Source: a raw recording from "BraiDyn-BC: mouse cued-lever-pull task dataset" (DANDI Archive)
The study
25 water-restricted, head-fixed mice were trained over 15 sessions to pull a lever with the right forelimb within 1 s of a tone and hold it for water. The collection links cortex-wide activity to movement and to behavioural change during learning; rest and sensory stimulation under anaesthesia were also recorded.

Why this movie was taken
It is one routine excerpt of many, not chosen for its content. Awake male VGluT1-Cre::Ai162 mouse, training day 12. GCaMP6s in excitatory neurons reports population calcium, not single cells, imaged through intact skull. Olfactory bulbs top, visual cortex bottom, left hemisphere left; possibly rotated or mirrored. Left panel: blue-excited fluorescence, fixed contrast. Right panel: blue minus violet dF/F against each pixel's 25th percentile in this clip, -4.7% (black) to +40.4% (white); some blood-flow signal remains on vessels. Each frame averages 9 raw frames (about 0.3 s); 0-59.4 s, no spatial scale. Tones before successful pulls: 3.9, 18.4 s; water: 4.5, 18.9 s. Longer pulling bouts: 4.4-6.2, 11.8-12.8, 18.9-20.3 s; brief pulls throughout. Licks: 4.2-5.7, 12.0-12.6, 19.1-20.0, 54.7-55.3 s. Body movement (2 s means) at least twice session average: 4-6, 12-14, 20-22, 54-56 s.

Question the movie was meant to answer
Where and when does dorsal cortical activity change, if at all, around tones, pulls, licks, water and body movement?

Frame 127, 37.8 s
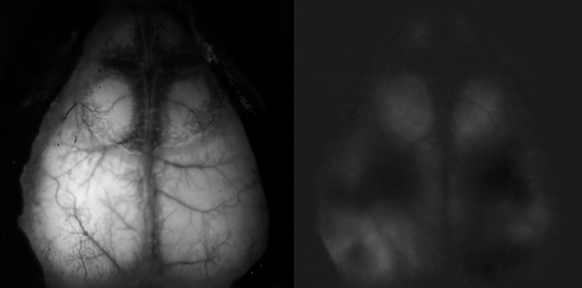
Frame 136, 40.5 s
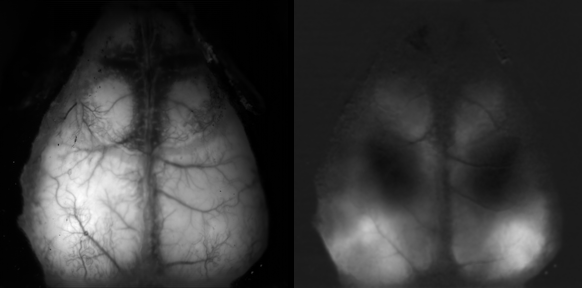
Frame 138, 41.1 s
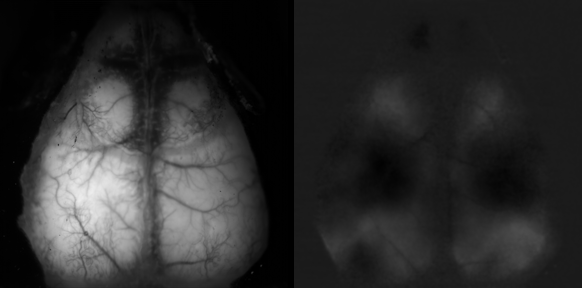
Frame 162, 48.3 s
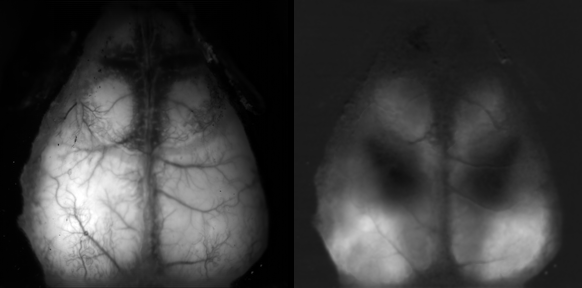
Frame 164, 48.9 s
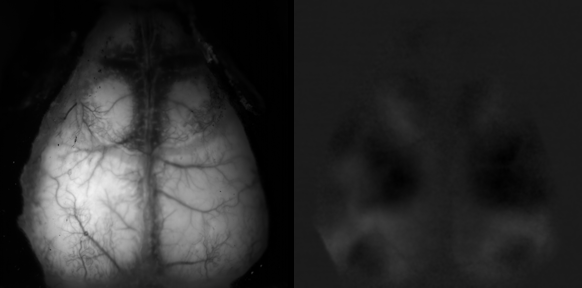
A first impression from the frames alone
A stereotyped posterior-on, central-off burst recurs without any listed event. Seen: the maps at 40.5 and 48.3 s are nearly superimposable. Both visual areas are strongly raised, both frontal patches rise, and sharply bounded ovals of central somatosensory cortex stay dark. Weaker versions occur at 1.5 and 34.2 s. No lick, pull or water is listed at these moments, and body movement is half the session average or less. Inference: such repeatability suggests an attractor-like network event (quiet wakefulness, drowsiness, micro-arousal), a repeated visual input, or an abnormal hypersynchronous event in a GCaMP6 line. The listed tones are only those before successful pulls, so a failed-trial tone or rig event is not excluded.

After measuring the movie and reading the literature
Brief visual-cortex bursts between lever pulls
In two awake mice, both visual areas at the back of the cortex repeatedly lit up for under a second or two, usually with weaker frontal patches and a quiet body-sensation area, and in one of them this also happened at rest with no tones or water, so it is probably resting activity although eye movements were not checked.

The cause could not be tested here: eye video, failed-trial tones and electrical recordings were not available. One test came out against the first reader: frames with this layout are no commoner than in phase-randomised data (14 v 25), so 'attractor' is not supported; only peak amplitude stands out.

What is seen is solid. At 40.5 and 48.3 s both visual areas brighten by 24-29% for well under a second, with frontal patches at 5-8% and central somatosensory cortex near baseline; the maps correlate at 0.97. The raw blue panel, without subtraction or percentile baseline, shows it too, with flat corners and no shift, so processing is unlikely to have made it. Averaging over 0.3 s does hide any rhythm and the true onset order. Weaker relatives occur at 1.5 and 34.2 s.

The central ovals do not dip with the burst; they are already low and rise a little at 48.3 s. The events are not copies: either hemisphere can lead, amplitude is graded, and frontal cortex was active before the 40.5 s event.

Across six movies 24 peaks match; 20 of them, in 4 movies and 2 of 4 mice, show high visual with quiet central cortex, and 16 of the 20 also show frontal patches. The most useful movie is the same mouse at rest on day 7: 10 matches in a minute with no tones or water, none during pulls, and movement lower than shifted times give (p=0.002). But low movement is significant in only 1 of 6 movies, although 18 of 24 matches fall below session-average movement against about 13 expected (hand count). Two mice do not clearly show it.

A missed-trial tone is unlikely: the three datable bursts come 2.3-2.8 s after a pull, the listed tones 4.0-4.7 s, in keeping with the 3-4 s rule. I infer a spontaneous visual-frontal motif of mostly still moments (about 65%). Eye or eyelid movement is the main open rival. Interictal-like events share brevity, size and symmetry but are usually largest anterolaterally, and the authors state their mice lacked them (figure not viewed).

No passage I read in the source paper reports these bursts. The nearest paper opened, PMC5328594, already describes recurring spontaneous motifs in awake mice. What remains is this layout between lever pulls in two mice. A hint that 8 of 9 task bursts fall 2.2-3.2 s after a pull is post hoc and weakens when stillness is required.

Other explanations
1. Visual input, saccade, blink or eyelid opening, about 18%, untested. For: visual cortex dominates and onset is fast. Against a common flash only: at f135 one hemisphere leads, bias varies, image corners do not change. An eye movement or eyelid opening is not excluded; the dataset has eye video, not available here.
2. Abnormal interictal-like GCaMP6 event, about 8%, not settled without LFP. For: brief, >10%, bilateral, locally about 0.08-0.17 per s in mouse 61. Against: published events are usually largest in anterolateral somatosensory/motor/frontal cortex and lower or rarer in visual cortex; amplitude and side vary; the authors report no such signs (Fig. S2 not seen).
3. Failed-trial tone, about 3%. Against: matches at rest without tones; the rule is 3-4 s, extended by 3-4 s after a premature pull; the five listed tones with an earlier pull in the clip (3 mice) come 4.0-4.7 s after its end, whereas the 34.2, 40.5 and 48.3 s bursts come 2.3-2.8 s after. For: they precede the next pull by 0.9-1.6 s, and failed-trial tone times were not seen.
4. Preparation for a pull or timed waiting, about 4%; see novel_case.
5. Imaging, motion or blood-flow artefact, about 2%. Against: raw blue fluorescence, no shift, flat background.

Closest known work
Nearest opened: PMC5328594 (Xiao 2017, opened in part): recurring spontaneous wide-field GCaMP motifs in awake and anaesthetised mice that reflect intracortical projections. Same: spontaneous mesoscale patterns. Differs: spike-triggered maps; I found no visual-plus-frontal burst tied to stillness. What is left as new is only this layout and its place between lever pulls, in two mice.
PMC5174115 (review, opened in part): cites Mohajerani 2010 (mirrored bilateral activity, anaesthetised and awake) and 2013 (spontaneous motifs). Same kind; different reporter, mainly sleep/anaesthesia. Mohajerani 2013 (PMC3928052) could not be opened.
PMC12894671 (opened in part): spontaneous 5-Hz bouts in awake visual cortex, median 540 ms. Same: brief awake visual bouts. Differs: voltage imaging; rhythm invisible at 0.3 s frames; frontal patches not found in the passages read.
PMC5604087 (opened in part): aberrant GCaMP6 events; similar brevity, size, symmetry; different main location.
PMC9876570 (opened in part): cortex around awake ripples; not this map. PMC11136495 (opened in part): movement/arousal-related activity; no match found.

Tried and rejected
Light flash, flicker, image shift, duplicate frames: none found. Tone: made unlikely by rest movies and tone-pull timing. Event-locked central suppression: rejected. Attractor-like excess of matching frames: came out against, 14 real v 25 surrogate. Pre-pull preparation: gaps to the next pull at rest are 0.9-8.7 s. Anticipatory timing: weakens when stillness is required and loses one of nine events by my exclusion. Olfactory-bulb signal as a state marker: correlation with template strength only -0.05 to -0.28. One analysis produced no output and was repeated in parts. Not run: a randomised pooled movement test (only the hand count above), as I kept the last call for handing in; matching within raw blue panels of the other movies.

